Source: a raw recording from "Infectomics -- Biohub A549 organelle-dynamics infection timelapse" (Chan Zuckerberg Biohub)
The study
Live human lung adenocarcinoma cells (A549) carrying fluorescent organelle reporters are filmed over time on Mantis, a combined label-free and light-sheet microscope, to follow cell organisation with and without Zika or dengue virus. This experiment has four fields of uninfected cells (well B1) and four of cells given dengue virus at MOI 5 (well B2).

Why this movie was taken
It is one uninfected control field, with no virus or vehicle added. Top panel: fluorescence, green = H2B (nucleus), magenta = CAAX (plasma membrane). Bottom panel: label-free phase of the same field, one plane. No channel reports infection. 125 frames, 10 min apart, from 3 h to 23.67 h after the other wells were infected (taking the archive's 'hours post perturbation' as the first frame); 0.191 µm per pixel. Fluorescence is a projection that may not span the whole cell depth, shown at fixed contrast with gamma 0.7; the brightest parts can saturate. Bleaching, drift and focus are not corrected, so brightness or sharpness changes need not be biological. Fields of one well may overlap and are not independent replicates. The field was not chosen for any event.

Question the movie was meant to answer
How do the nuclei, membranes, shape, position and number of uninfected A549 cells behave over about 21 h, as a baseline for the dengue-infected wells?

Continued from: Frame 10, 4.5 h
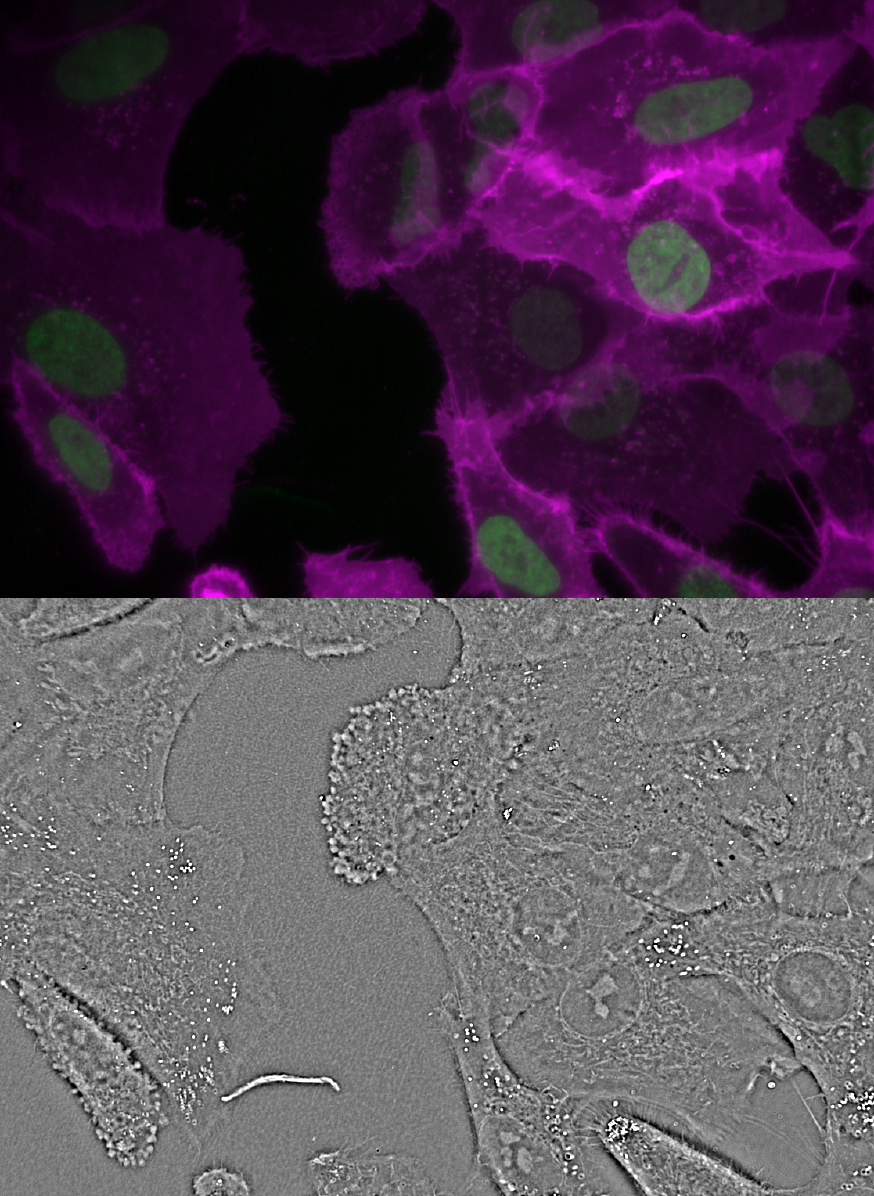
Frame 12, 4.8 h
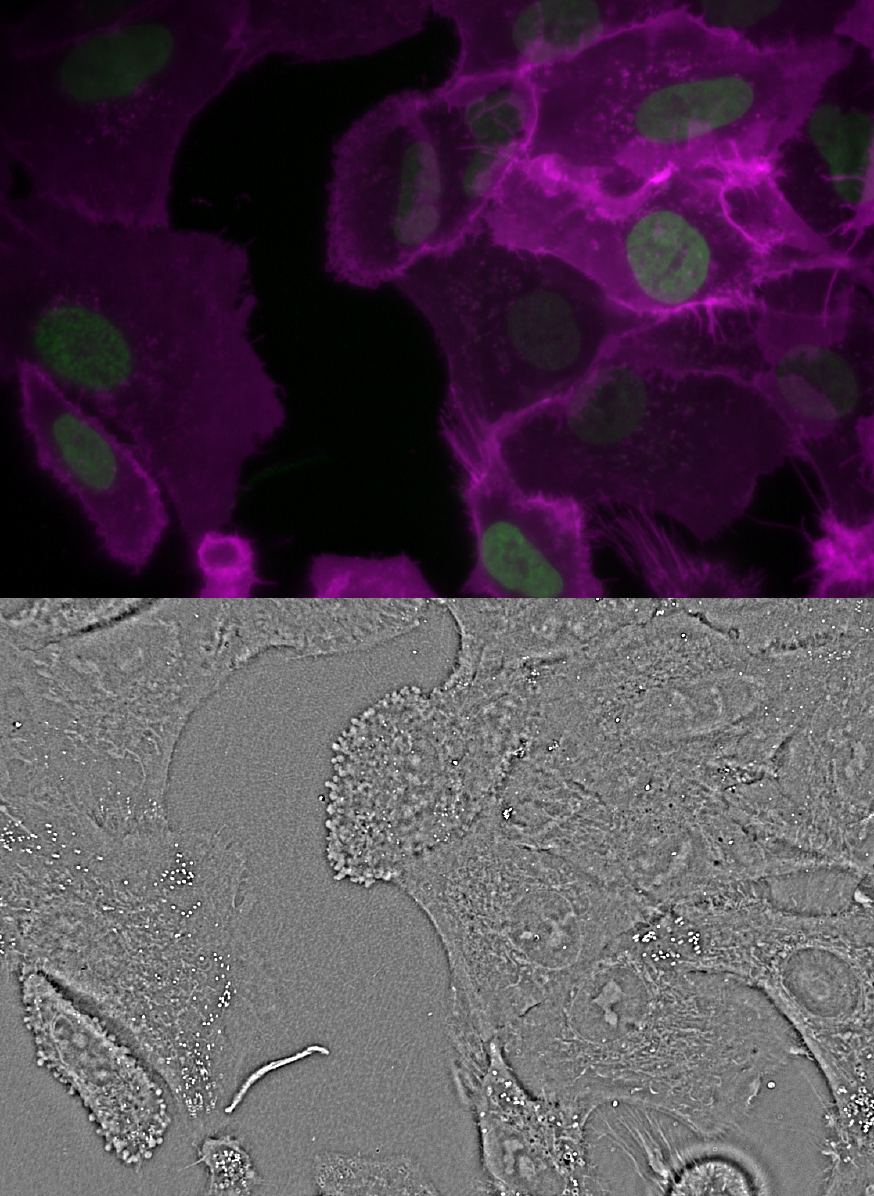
The spindle-shaped cell that was parting from its neighbour has rapidly rounded up. By 4.7 h its elongated body has withdrawn from the vacated substrate, leaving a fan of straight CAAX-bearing retraction fibres, and phase shows a smooth, strongly refracting dome. This supports the thickening inferred at 4.5 h. Such abrupt rounding, with tethers still attached, suggests mitotic entry, when other cells dismantle focal adhesions while cortical actomyosin and osmotic pressure raise the cell. Most of the cell lies beyond the field edge and its chromatin is out of view, so detachment or early death remains possible.

Across the gap, the broad, spread cell beside the elongated one has probably entered prophase: its H2B turns coarsely speckled by 4.8 h, as condensing chromosomes would, while its lamella is still spread. Other visible nuclei remain in interphase.

The gap-bordering cell is also withdrawing its tip: the body tapers to a sharper point in phase, while CAAX fibres remain toward the gap. The brightest nucleus's cell has probably pulled back locally too, with new strands beneath it. The small rounded structure at the bottom of the gap now extends further in on a stalk, without detectable H2B, making a protrusion from an off-field cell more likely.

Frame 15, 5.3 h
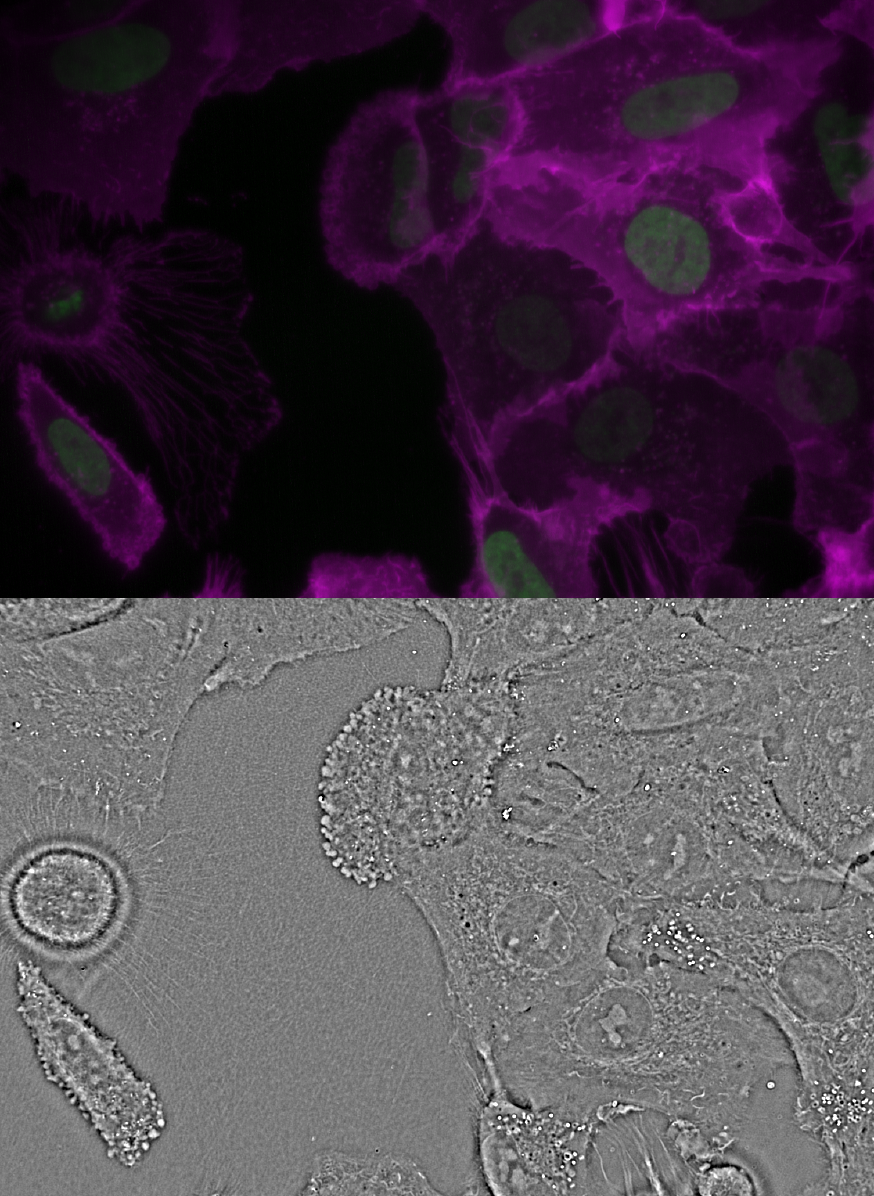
The spread cell beside the elongated cell, across the gap from the crowded group, proceeds from prophase into mitosis proper. It pulls its broad lamella in within about ten minutes and is nearly spherical by 5.2 h, leaving CAAX-lined retraction fibres that still mark its old footprint. Its H2B collapses from a large speckled nucleus into a compact mass of roughly 30 µm² by 5.0 h and an irregular bar by 5.3 h, which fits prometaphase approaching metaphase. In other cells such fibres help orient the spindle and act as a memory of interphase shape that guides respreading (PMC7614879).

The visible part of the dome that rounded up earlier is now smaller, with a rough lobe and new CAAX-bearing protrusions beside it. It may be dividing or respreading, but most of the cell lies beyond the field edge and its chromatin is hidden, so neither is established.

The stalked structure at the bottom of the gap has crumpled and withdrawn to a few spikes, which supports its being an off-field cell's protrusion. At the gap's upper margin, a knob at 5.0 h has flattened into a lamella that advances slightly.

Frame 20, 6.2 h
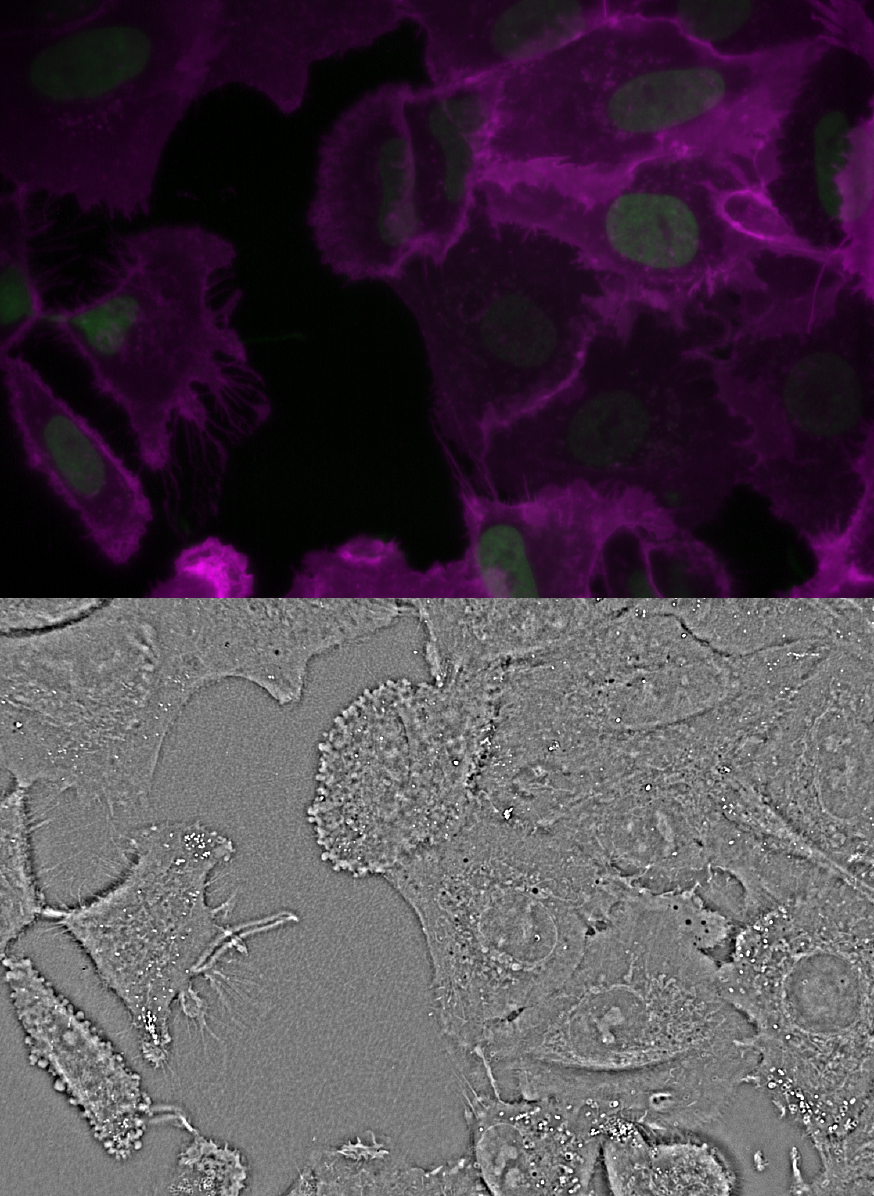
The condensed cell completes division, but its daughters stay tied by an H2B-bearing thread. By 5.5 h a deep furrow splits the sphere into two lobes, presumably cut by a contractile actomyosin ring; anaphase itself is not resolved. The daughters flatten from 5.7 h and their nuclei enlarge as chromatin decondenses, yet by 6.2 h the gap-facing nucleus is drawn into a teardrop whose tail runs continuously along the thin cytoplasmic bridge. This is probably a chromatin bridge from incomplete chromosome separation, although non-nucleosomal H2B can also collect in intercellular bridges (PMC6912571). The same daughter extends lamella along and between its mother's CAAX-lined retraction fibres, so retained adhesions probably guide respreading.

The earlier dome almost certainly divided too. By 5.7–5.8 h bright, compact H2B returns to view, and by 6.0 h two nuclei lie in two adjoining cells with a CAAX border between them; the furrow itself formed out of view. This argues against detachment or early death.

In the crowded group, a granule-rich process collapses toward its cell body by 6.2 h, exposing a neighbour's smoother sheet. At the gap's upper margin, a knob at 6.0 h becomes a pointed lamella by 6.2 h.

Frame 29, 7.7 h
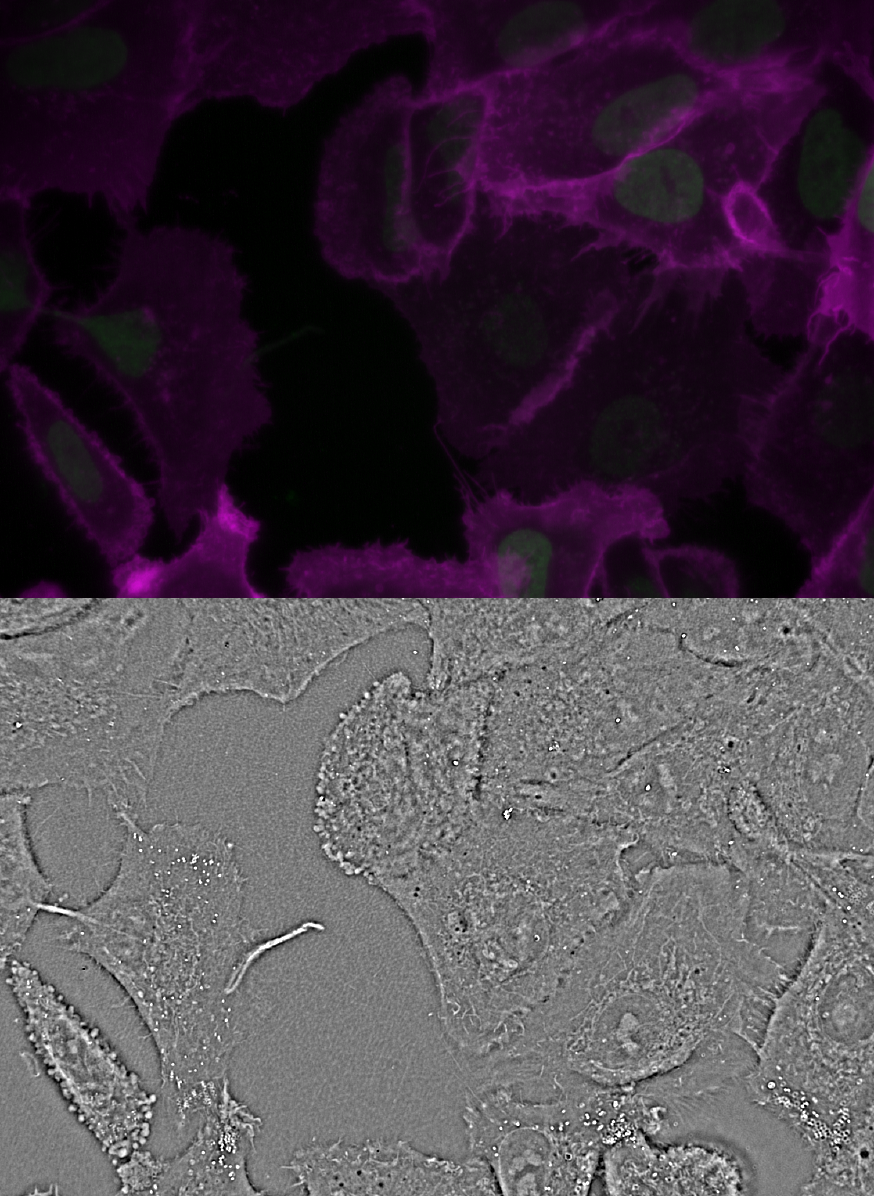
The gap-facing daughter has finished reclaiming its mother's footprint. Its lamella fills the spaces between the CAAX-lined retraction fibres quickly, covering nearly all of them by about 6.7–7.0 h, then stops advancing. The cell becomes flatter and lower in contrast, and its margin settles near the old boundary, which supports adhesion-guided respreading. Its nucleus remains a teardrop, with a thinning H2B thread still running along the bridge to its sister more than two hours after furrowing. Trapped chromatin delays abscission in other mammalian cells (PMC8699595), which could explain why the bridge persists.

The CAAX-bright cell below repeatedly probes this daughter. Its ruffle extends to the new lamella by 6.7–7.0 h, withdraws by 7.2 h leaving fibres, then ruffles and reaches it again by 7.7 h. Contact-induced retraction could explain this, but the cell was already cycling before contact.

In the crowded group, the granule-rich process has cleared away and a neighbour's sheet spreads there. The brightest nucleus shifts about 10 µm to abut the elongated one, probably as its cell body is repositioned, while its lower margin becomes a fringe of short strands. No new mitosis or apoptotic fragmentation appears.

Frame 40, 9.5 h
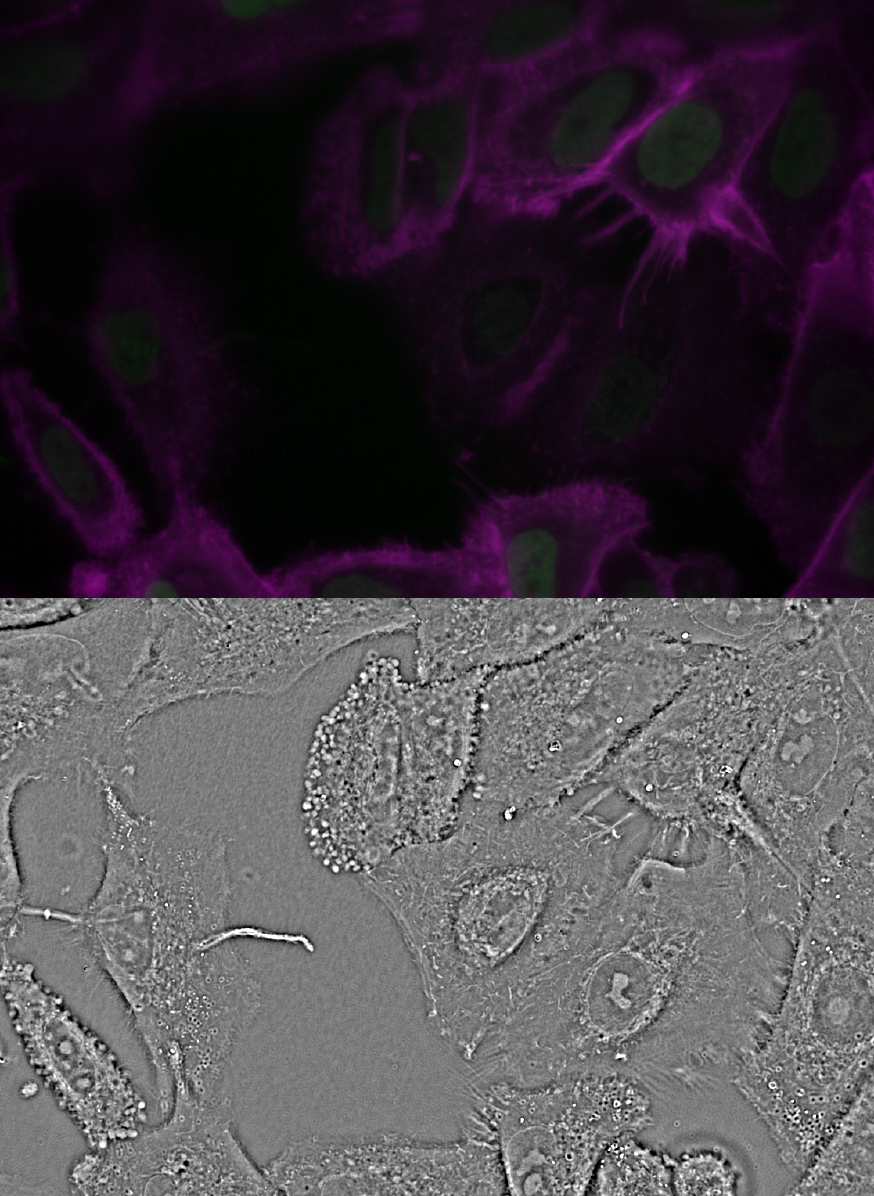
The sisters' chromatin tie is coming apart while their cytoplasmic bridge survives. The H2B thread thins through 8.2–8.5 h and is no longer detectable by about 9.0 h, and the gap-facing nucleus loses its tail and becomes more oval, as if the bridging chromatin snapped or was drawn back. Phase still shows the bridge, with a bead from about 8.3 h that is probably the midbody, so abscission appears incomplete four hours after furrowing.

In the crowded group, the cell with the brightest nucleus is withdrawing its rear. The strands along its lower margin lengthen by about 8.2 h, and the margin retracts mostly between 8.8 and 9.5 h, leaving branching CAAX-lined fibres over the neighbour's sheet. These are probably held by remaining adhesions while actomyosin pulls the body in. Its nucleus shifts away from that margin and separates from the elongated one, so the abutment at 7.7 h was temporary. Between the two cells, overlap gives way to a straight CAAX-bright, phase-dark border, probably a cell contact under tension.

The cell below keeps cycling ruffles, but its nucleus has now entered view, suggesting real forward movement. CAAX blurring around the gap is probably lost fluorescence focus, since phase still shows the margins.

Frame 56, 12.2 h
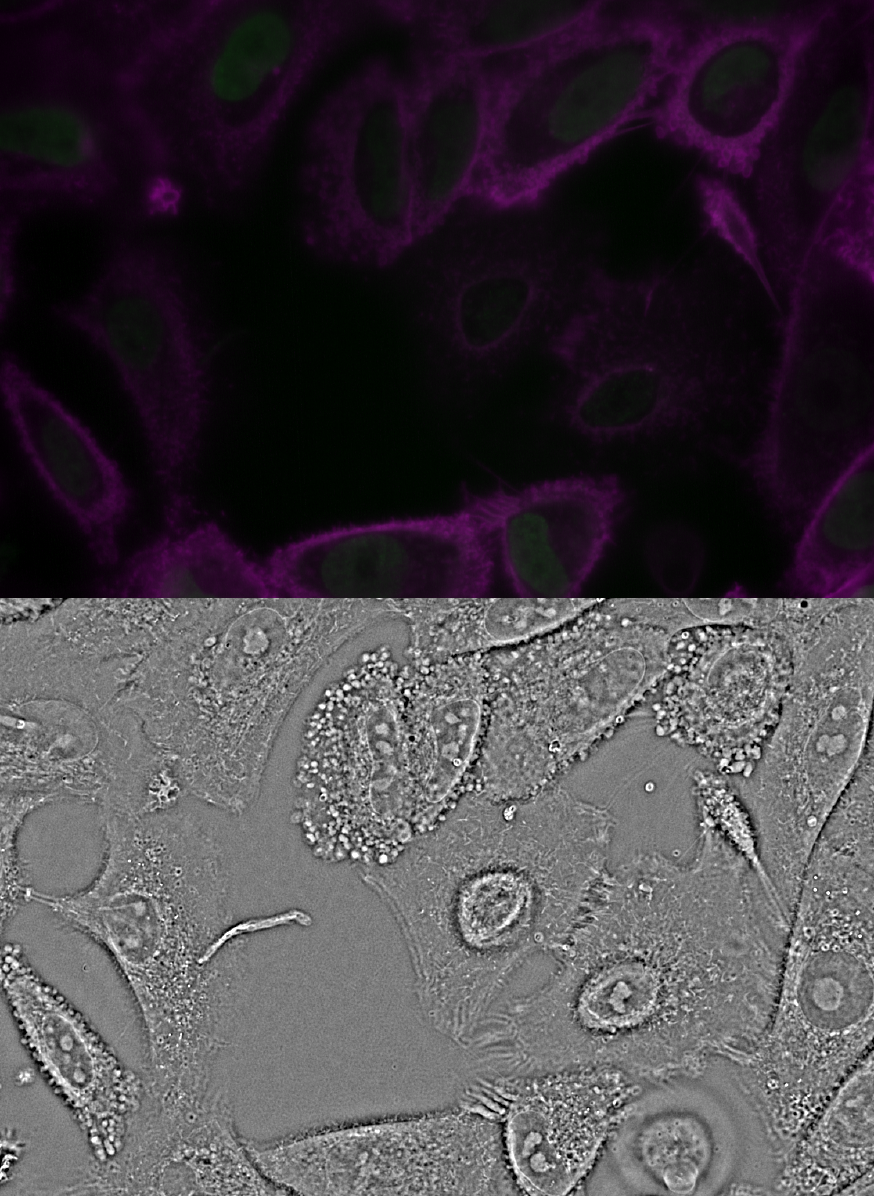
The cell with the brightest nucleus completes its rear withdrawal. Its fan of fibres merges into one long tether by about 10.5 h, which thins by 11.3 h and is lost by 12.2 h, as expected if actomyosin keeps pulling until the last adhesion fails. The cell becomes compact and granule-rich, baring substrate. Its H2B narrows to a crescent by 11.8–12.2 h, with granular material in the hollow; without brightening, this fits a nucleus indented or tilted out of the imaged depth better than pyknosis. The CAAX-bright spindle beside it parts from it by 11.2 h but keeps a thin tail toward the cell beyond the flat pair, so it is probably that neighbour's process.

The two flat cells beneath are pulling apart: a small window opens and serrated strands mark their remaining contact, while their perinuclear zones contract and refract more in phase, suggesting thickening there.

At the gap's upper margin, a nucleus follows the lamella inward and the front approaches the gap-facing daughter, so this is real migration. The sisters' bridge no longer shows a clear bead, but abscission is unproven.

At the bottom, one daughter of the earlier dome's division rounds up again at about 10.0 h and carries a large, CAAX-lined bleb near 12.0 h. So soon after dividing, a second mitosis is implausible; detachment or injury fits better.

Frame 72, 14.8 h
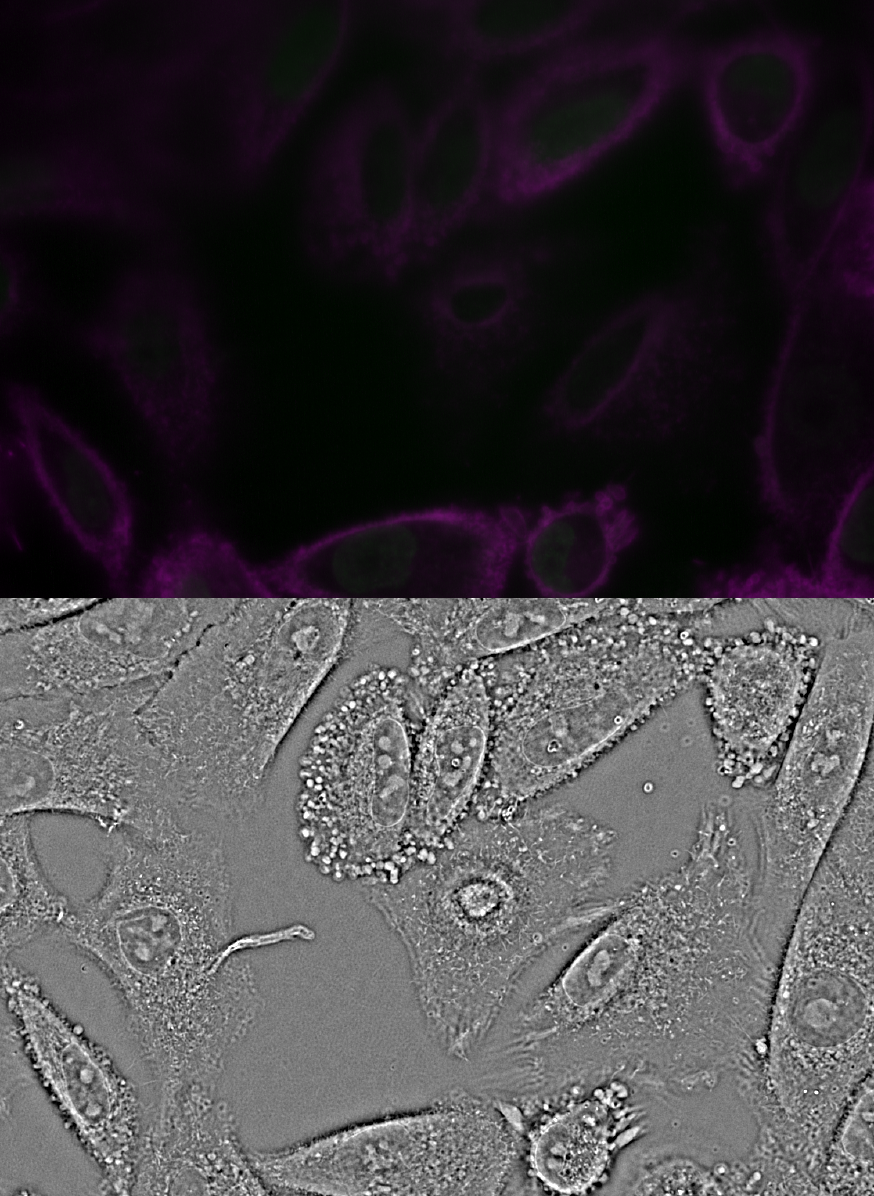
The CAAX-bright spindle is lost as the trailing process of a neighbour. Its tail lengthens through a small branched node, toward the cells beyond the flat pair, and within ten minutes of 13.0 h the whole process has gone, leaving only a faint strand and a dot on the neighbour's edge. It was probably reeled in once its last adhesion failed, though detachment is possible.

The two flat cells keep parting. Their window widens from about 13.0 h, leaving fibres and substrate between them. One cell's nucleus turns and lengthens, probably as pulling realigns its cell body. The other's nuclear region shrinks into a compact refractile mound while its lamella stays spread; thickening or turning is likelier than apoptosis, since no H2B condensation is visible.

The cell below contracts more abruptly from about 14.0 h, rounding up with CAAX-bright knobs and stubby retraction fibres. Its H2B is still diffuse, so mitosis is not established. Beside it, the rounded daughter remains a sphere at the field edge without respreading. In the crowded group's compact cell, H2B is still a cap at one end of the cell, beside granular cytoplasm, without the brightening expected of condensation.

